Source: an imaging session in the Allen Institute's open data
# A film sways the pace of a running mouse and drives its visual cortex

This mouse ran for 76 minutes, covered about 1.4 km, and never paused for as long as three seconds. It had no task, and the films on the screen played regardless of what it did. Yet when one film was shown 20 times, the mouse sped up at the same moments again and again.

That changes how its visual cortex should be read. Excitatory neurons in the upper layers were 25% more active when the mouse ran fast than when it ran slowly, which looks like the familiar boost that running gives to vision. At matched moments of the film, the difference was 2%. The film was driving both the neurons and the legs.

The unbroken running also offers a long view of the circuit in one behavioural state. In that state a few neurons fired when the rest fell quiet. The total response did not fade with repetition, while single responses slowly grew and shrank.

## The circuit and the experiment

Layer 2/3 of primary visual cortex receives visual signals largely through layer 4, mixes them with local and feedback input, and passes the result to other cortical areas. Its excitatory pyramidal neurons fire sparsely, held in check by inhibitory interneurons. Other work shows that their visual responses grow when a resting mouse starts to run (Pakan and colleagues, eLife, 2016).

The animal was a four-month-old female, head-fixed on a disc and viewing passively. Excitatory neurons of the Cux2 class carried the calcium indicator GCaMP6f. Eight planes, from 75 to 250 µm deep and 400 µm across, were each imaged 9.5 times a second. They held 353 distinct, active cell bodies, counting only once any cell seen in two planes. "Activity" below means the firing inferred from calcium transients.

The mouse watched 26 minutes of clips shown once each, then an 81-second film 20 times in a row, then 24 more minutes of single clips. The pictures themselves and measurements of the eye were not available. The recording therefore tells when the neurons and the mouse reacted, but not to what.

## 1. The film sways the running

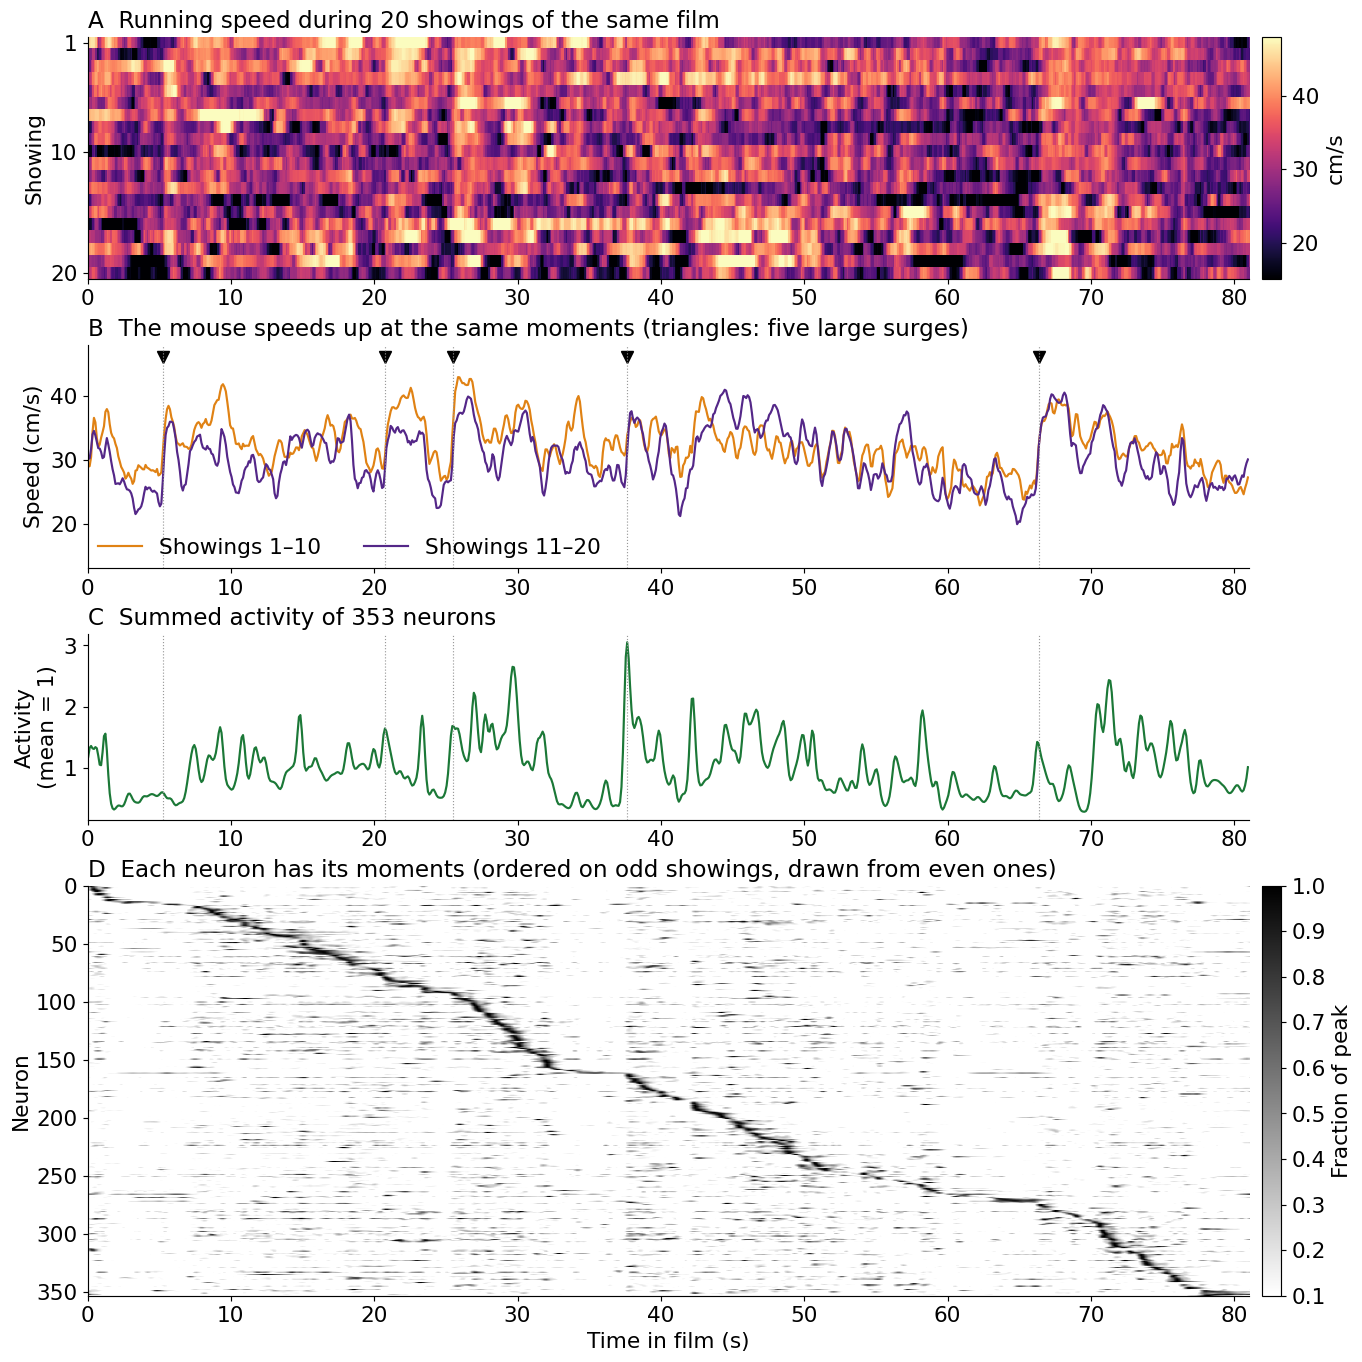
The mouse moved faster than 5 cm/s for 99.5% of the session, at a median of 31 cm/s. Its average speed rose and fell between 23 and 41 cm/s with the film (panels A and B). The speed profile of the first ten showings matched that of the last ten with a correlation of 0.69. Counting whole turns of the disc gave the same profile, so this was real running. The film accounted for 16% of the variance in second-to-second speed, enough to leave a clear pattern without dictating each stride.

Five large, abrupt surges stood out, each found separately in odd and even showings. At these moments the mouse gained 7 to 13 cm/s in under a second, and it sped up on 92 of the 100 occasions. The moment of steepest acceleration typically varied by only 30 to 120 ms between showings.

The mouse did not need this day's repetitions to acquire the pattern, though whether it had seen the film before is unknown. Its first showing already resembled the other nineteen (correlation 0.34, against at most 0.26 when shifted in time). The locking neither strengthened nor faded overall, although the surge at 38 seconds grew over the showings.

The imaged neurons burst at four of the five surges, briefly reaching two to five times their mean activity (1.4 to 3 times in the smoothed trace of panel C). These bursts peaked less than one imaging frame before the steepest acceleration, too close to establish an order. Three observations argue against their being a command to run. The most dependable surge, five seconds into the film, came on all 20 showings while the population stayed below its mean. Of the film's 27 population bursts, nine were followed by speeding up and seven by slowing down. And a larger burst on a given showing did not bring a larger surge (correlation 0.02).

Films and sounds are known to evoke stereotyped, uninstructed movements in mice (Bimbard and colleagues, Nature Neuroscience, 2023). My guess is that image motion or sudden scene changes adjusted this mouse's pace through a fast visuomotor route, perhaps the superior colliculus. The trigger for the first surge may have lain outside the part of the visual field that these neurons see.

## 2. Once the mouse is running, speed adds little

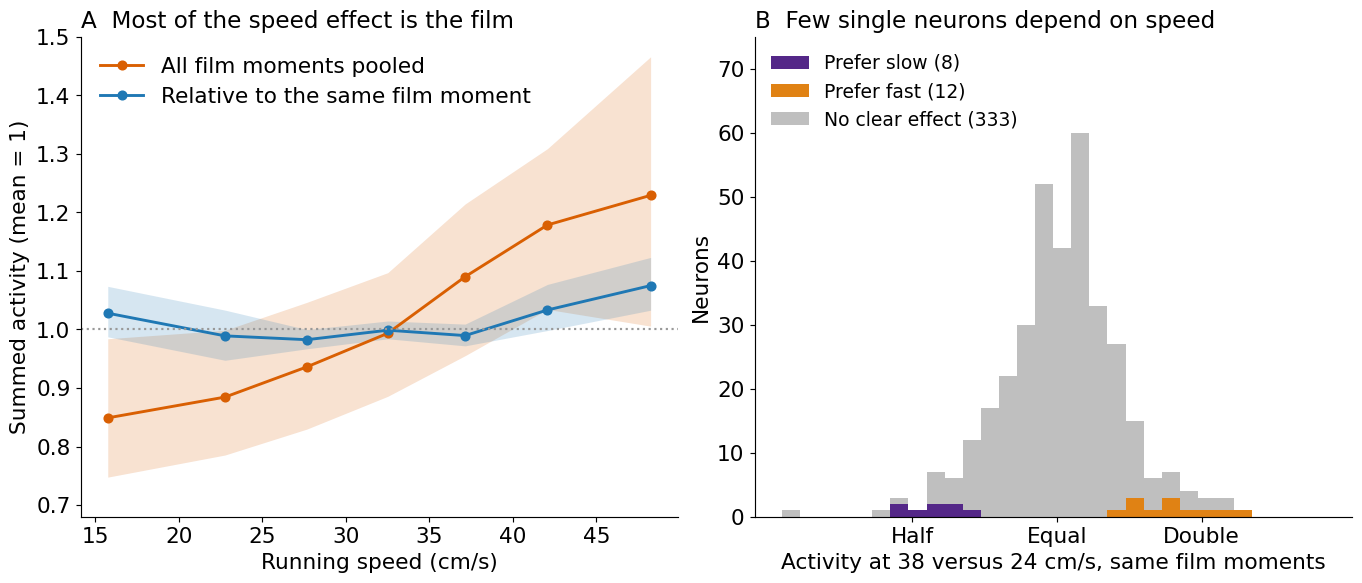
With all moments of the film pooled, the population was 25% more active at about 39 cm/s than at about 23 cm/s. But the mouse tended to run fast during the passages that excited the cortex. Its average speed and the average activity followed similar courses through the film (correlation 0.42).

The repeated showings separate the two influences. At any one moment of the film, the seven fastest showings averaged 38 cm/s and the seven slowest 24 cm/s. Across that nearly identical speed gap, activity differed by 2%, with a 95% interval from −2% to +6%. Speed borrowed from a different showing, which the neurons could not have sensed, reproduced almost the whole apparent boost, at 22%.

Speed was not entirely without effect. Above 45 cm/s, activity was about 7% higher than usual for that moment of the film, though below 20 cm/s it was no lower than usual (panel A, with 95% intervals shaded).

A change of speed mattered more than speed itself. At matched moments, activity was 9% higher when the mouse had gained about 7 cm/s over the past second than when it had lost as much (95% interval 4% to 11%). This lift trailed the acceleration by about 0.4 seconds, and might reflect a brief rise in arousal or an accompanying eye movement.

Twenty neurons, or 6%, depended on speed at matched moments, where chance would give about three (panel B). Twelve were more active when the mouse ran fast, by a median factor of 1.7. Eight were less active, by a factor of 0.57. Sixteen of the twenty leaned the same way during the single clips. Seven of the eight that preferred slow running lay at 175 µm or deeper, though so few cells give only a hint of layering. In the median neuron, speed explained less than 0.1% of the variation between showings.

One guess is that the arousal and neuromodulatory input that accompany locomotion were already near their ceiling. Holding a faster pace would then change little. The step from rest to running, which this mouse never provided, could still be large. The few speed-sensitive neurons may receive a more specific signal about self-motion.

## 3. Nearly every active neuron has a few moments of its own

The code for the film was sparse and dependable, as expected of this layer (first figure, panel D). Of the 353 neurons, 352 followed the film better than chance. The median neuron's average response on odd showings matched that on even showings with a correlation of 0.83. It was 0.81 after discounting the glow of surrounding axons and dendrites.

The median neuron had two main peaks, the larger lasting about 0.85 seconds in fluorescence, which outlasts the firing. It spent only 1.5 of the 81 seconds above half its maximum. About 3% of the neurons were visibly active at any instant. This was enough for one instant of the population's fluorescence on a held-out showing to place the film within half a second 90% of the time, where guessing would succeed about 1% of the time.

Depth mattered little. The film explained 31% of the fluorescence variance in the median neuron of the upper four planes and 28% in the lower four. Such sparseness probably arises because selective input must overcome strong local inhibition, so that only a well-matched scene takes a cell over threshold. Silent cells are largely invisible to this method, so these fractions describe the active population.

## 4. A few neurons fill the lulls

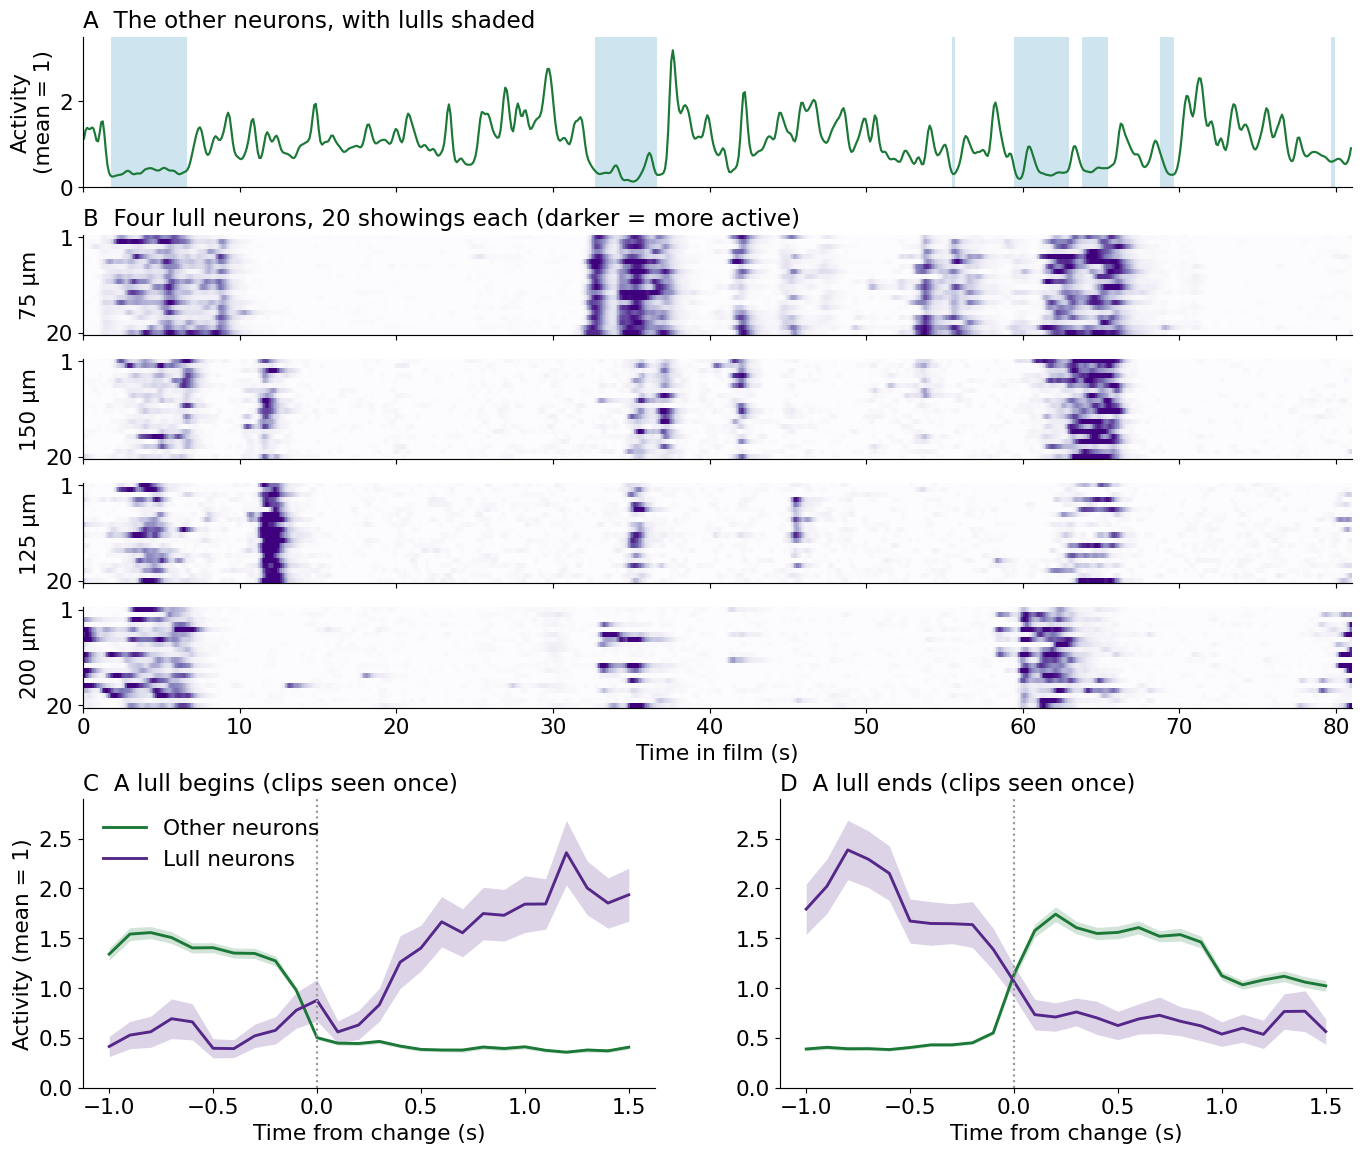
The film contained several lulls lasting seconds. In its quietest fifth, population activity fell to 44% of the level elsewhere, and 286 neurons dropped by more than half. Eleven neurons, or 3%, did the opposite and at least doubled their activity.

For some, this was a general trait that held across different footage. During the single clips, 309 neurons rose and fell with their neighbours and only eight went against them, where chance would give about four. Four of those eight, including the three that did so most strongly, also fired three to nine times more in the lulls of the repeated film (panels A and B). The other four showed no clear preference for these lulls.

The four lull neurons lay in different planes, from 75 to 200 µm deep, and included the second and fourth most active cells of the session. They supplied 2% of the summed activity outside the lulls and 25% within them. Their raw fluorescence rose in the lulls by 7 to 52%, so they were not merely standing out against a dimmer background. The mouse ran somewhat slower in lulls, 28 against 32 cm/s, but the four kept their preference when it ran faster than its median speed.

On average they switched on slowly and off quickly (panels C and D). Across 236 lull onsets in the single clips, their activity began to climb about 0.4 seconds after their neighbours fell quiet and stayed high for more than a second, although each cell fired clearly after only 12 to 34% of onsets. When the neighbours resumed, they dropped within about 0.2 seconds.

That asymmetry would fit release from inhibition. These cells may have an excitatory drive that is masked whenever their neighbours recruit interneurons. Other work offers a candidate circuit. Layer 2/3 Cux2 neurons include many that prefer low contrast, and running strengthens their low-contrast responses. VIP interneurons favour weak stimuli, while the somatostatin interneurons they inhibit favour strong ones (Millman and colleagues, eLife, 2020).

The lulls could thus be faint or still scenes that lift somatostatin inhibition. That is a guess, since neither the pictures nor the interneurons were observed, and the cells might simply be excited by something the quiet scenes contain. Two of the four also responded strongly at one moment outside the lulls, so they have visual preferences of their own.

## 5. A change of clip brings a brief burst from a changing cast

When one clip gave way to the next, population activity began to rise after about 120 ms and peaked near 200 ms. Between 100 and 350 ms it averaged 1.9 times its level in the preceding second. It fell to 1.3 times in the second half of the first second, and to 1.1 times in the next second. Activity rose at 43 of the 55 changes. The clips probably held further cuts of their own, since activity within them also tended to rise just after whole seconds.

Few cells carried each burst. A change newly recruited 3% of the neurons, against 2% in an arbitrary half-second, and the recruits differed from one change to the next. One neuron in the top plane, the most active of the session, answered 18 of the 55 changes and supplied a fifth of the extra activity. No other answered more than eight.

The layer therefore seems mostly to have reported the new picture, with little sign of a dedicated group announcing change. The fast decay probably reflects transient thalamic input, synaptic depression and inhibition catching up.

The mouse reacted unevenly. Its average gain after a change, 2.4 cm/s, was not statistically reliable. Yet 19 of the 55 changes were followed by a gain of more than 7 cm/s, twice as many as at arbitrary moments. Some cuts may therefore set off a surge, though most do not.

## 6. The depths depart from the usual response together

Dependable averages hid large differences between showings. Among 692 clear responses, each one neuron's peak at one moment of the film, the typical standard deviation was 92% of the mean. On about a quarter of showings a response reached less than a quarter of its usual size. Pairs of neurons shared almost none of this variation on average, with a correlation of 0.004.

The population nonetheless had structure that the pairwise average missed. When two showings departed from the usual pattern in the same way among the 182 upper neurons, they tended to do so among the 171 lower neurons too. In fluorescence this agreement had a correlation of 0.29, against about zero for shuffled showings. It was 0.25 between groups at least 75 µm apart in depth, and it survived allowing for speed and elapsed time. It halved in about two seconds and was nearly gone by ten.

What was shared was mainly which neurons responded. A common rise or fall in strength among the upper neurons predicted only 0.6% of the lower neurons' variation on held-out showings. A fixed relation between particular cells, such as brain movement might produce, predicted 1.6%. A relation that changed with the scene predicted 3.7%. All three shares are small, and most of the variation remained unexplained.

Gaze is the simplest candidate. If the eye rests in a slightly different position for a few seconds, every depth receives the same shifted picture, and which cells gain or lose depends on the scene. Recurrent connections that sustain alternative groups of neurons could do something similar. Without the eye's position, the two cannot be separated.

## 7. The total holds while single responses drift

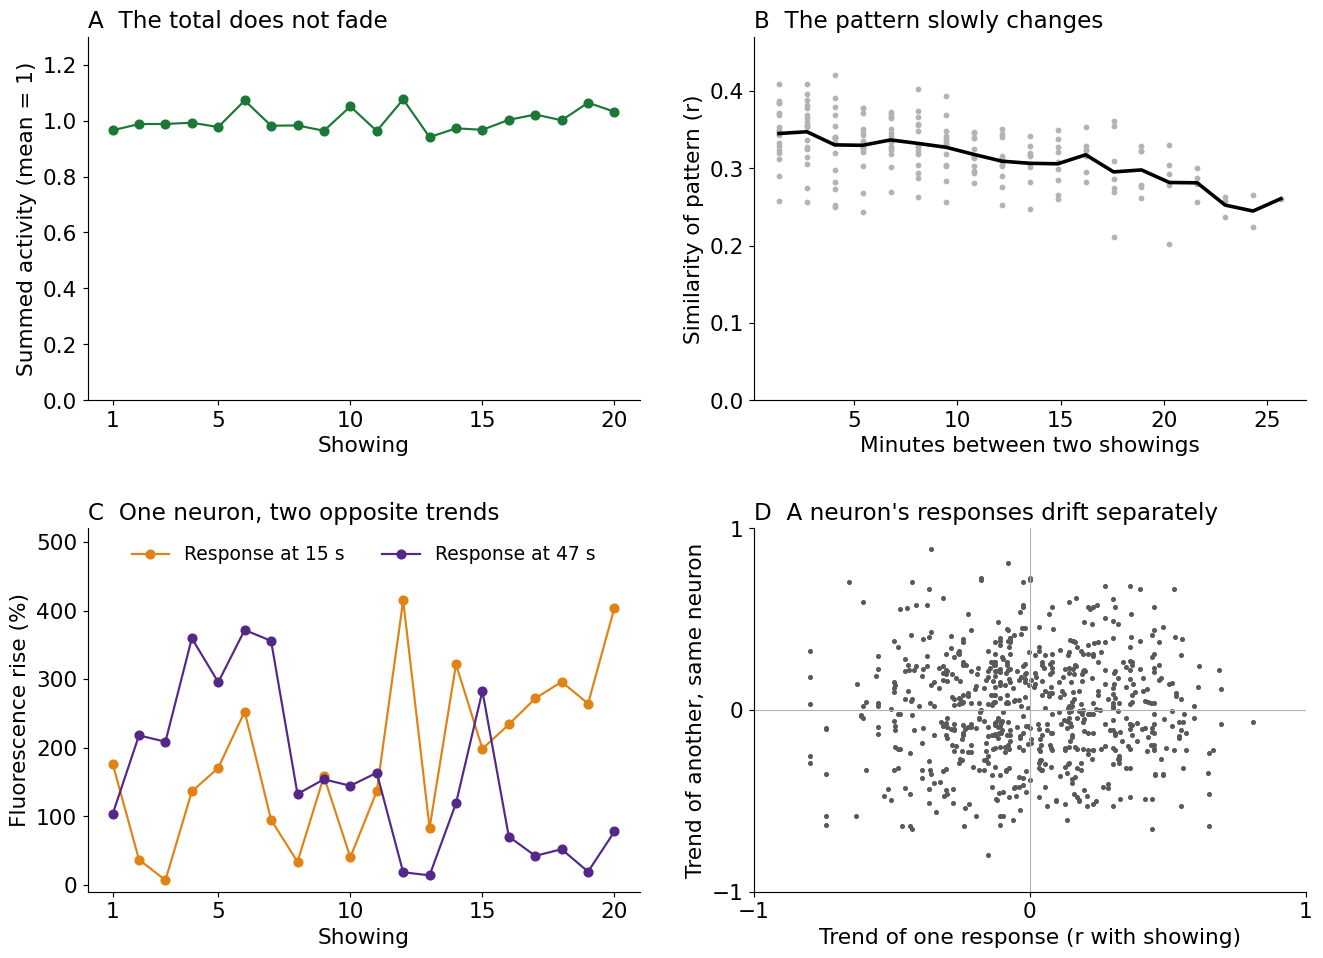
Twenty showings over 27 minutes did not tire the population. Its activity stayed between 94% and 108% of the mean on every showing (panel A). From the first five showings to the last five, activity rose 4% and response peaks fell 2%. Mean fluorescence above baseline did rise by 24%, but with unchanged peaks this more likely reflects a small baseline shift.

The single clips evoked only 5% more activity than the repeated film, and the late clips 7% less than the early ones. These comparisons involve different pictures, but they give no sign of strong habituation over the hour.

The pattern did change. Consecutive showings resembled each other with a correlation of 0.34, and showings at least 20 minutes apart with 0.27 (panel B). Of the 692 responses, 24 grew steadily and 22 shrank, where chance would give about eight in all. Thirty-nine such trends remained after allowing for running speed.

The main unit of change was the single response. Panel C shows an extreme case, a neuron whose response at 15 seconds grew while its response at 47 seconds dwindled. Across 181 neurons with well-separated responses, the trend of one told nothing about the trend of another (correlation 0.02, panel D). The same response on alternate showings did agree with itself, at 0.31. A cell slipping out of focus or changing its overall excitability would move all its responses together, so neither is the main cause. Fewer than one cell in ten drifted in its total activity, mostly upward and partly in step with its resting brightness, which may be optical.

The film stayed readable throughout. Patterns from the first five showings located moments in the last five with 85% accuracy, against 86% for patterns from the five just before them.

Xia and colleagues (Nature Communications, 2021) found that a neuron's separate responses to a film change largely independently over weeks. Here a similar signature appears within half an hour. Separate sets of synapses onto one cell may be changing in strength. A slow shift in gaze or pupil size would also affect each scene differently, however, so this drift cannot be taken as proof of plasticity.

## What this session adds

In one continuously running mouse, layer 2/3 followed the picture closely and the running speed hardly at all, apart from a small lift after accelerations. Its total activity was set largely by the scene and was steady across repetitions, while the cells supplying that activity varied over seconds and drifted over minutes. Even its quiet moments had their own active neurons. The mouse, for its part, was reacting to a film it had no reason to act on, and that reaction alone was enough to make its cortex appear tuned to speed.

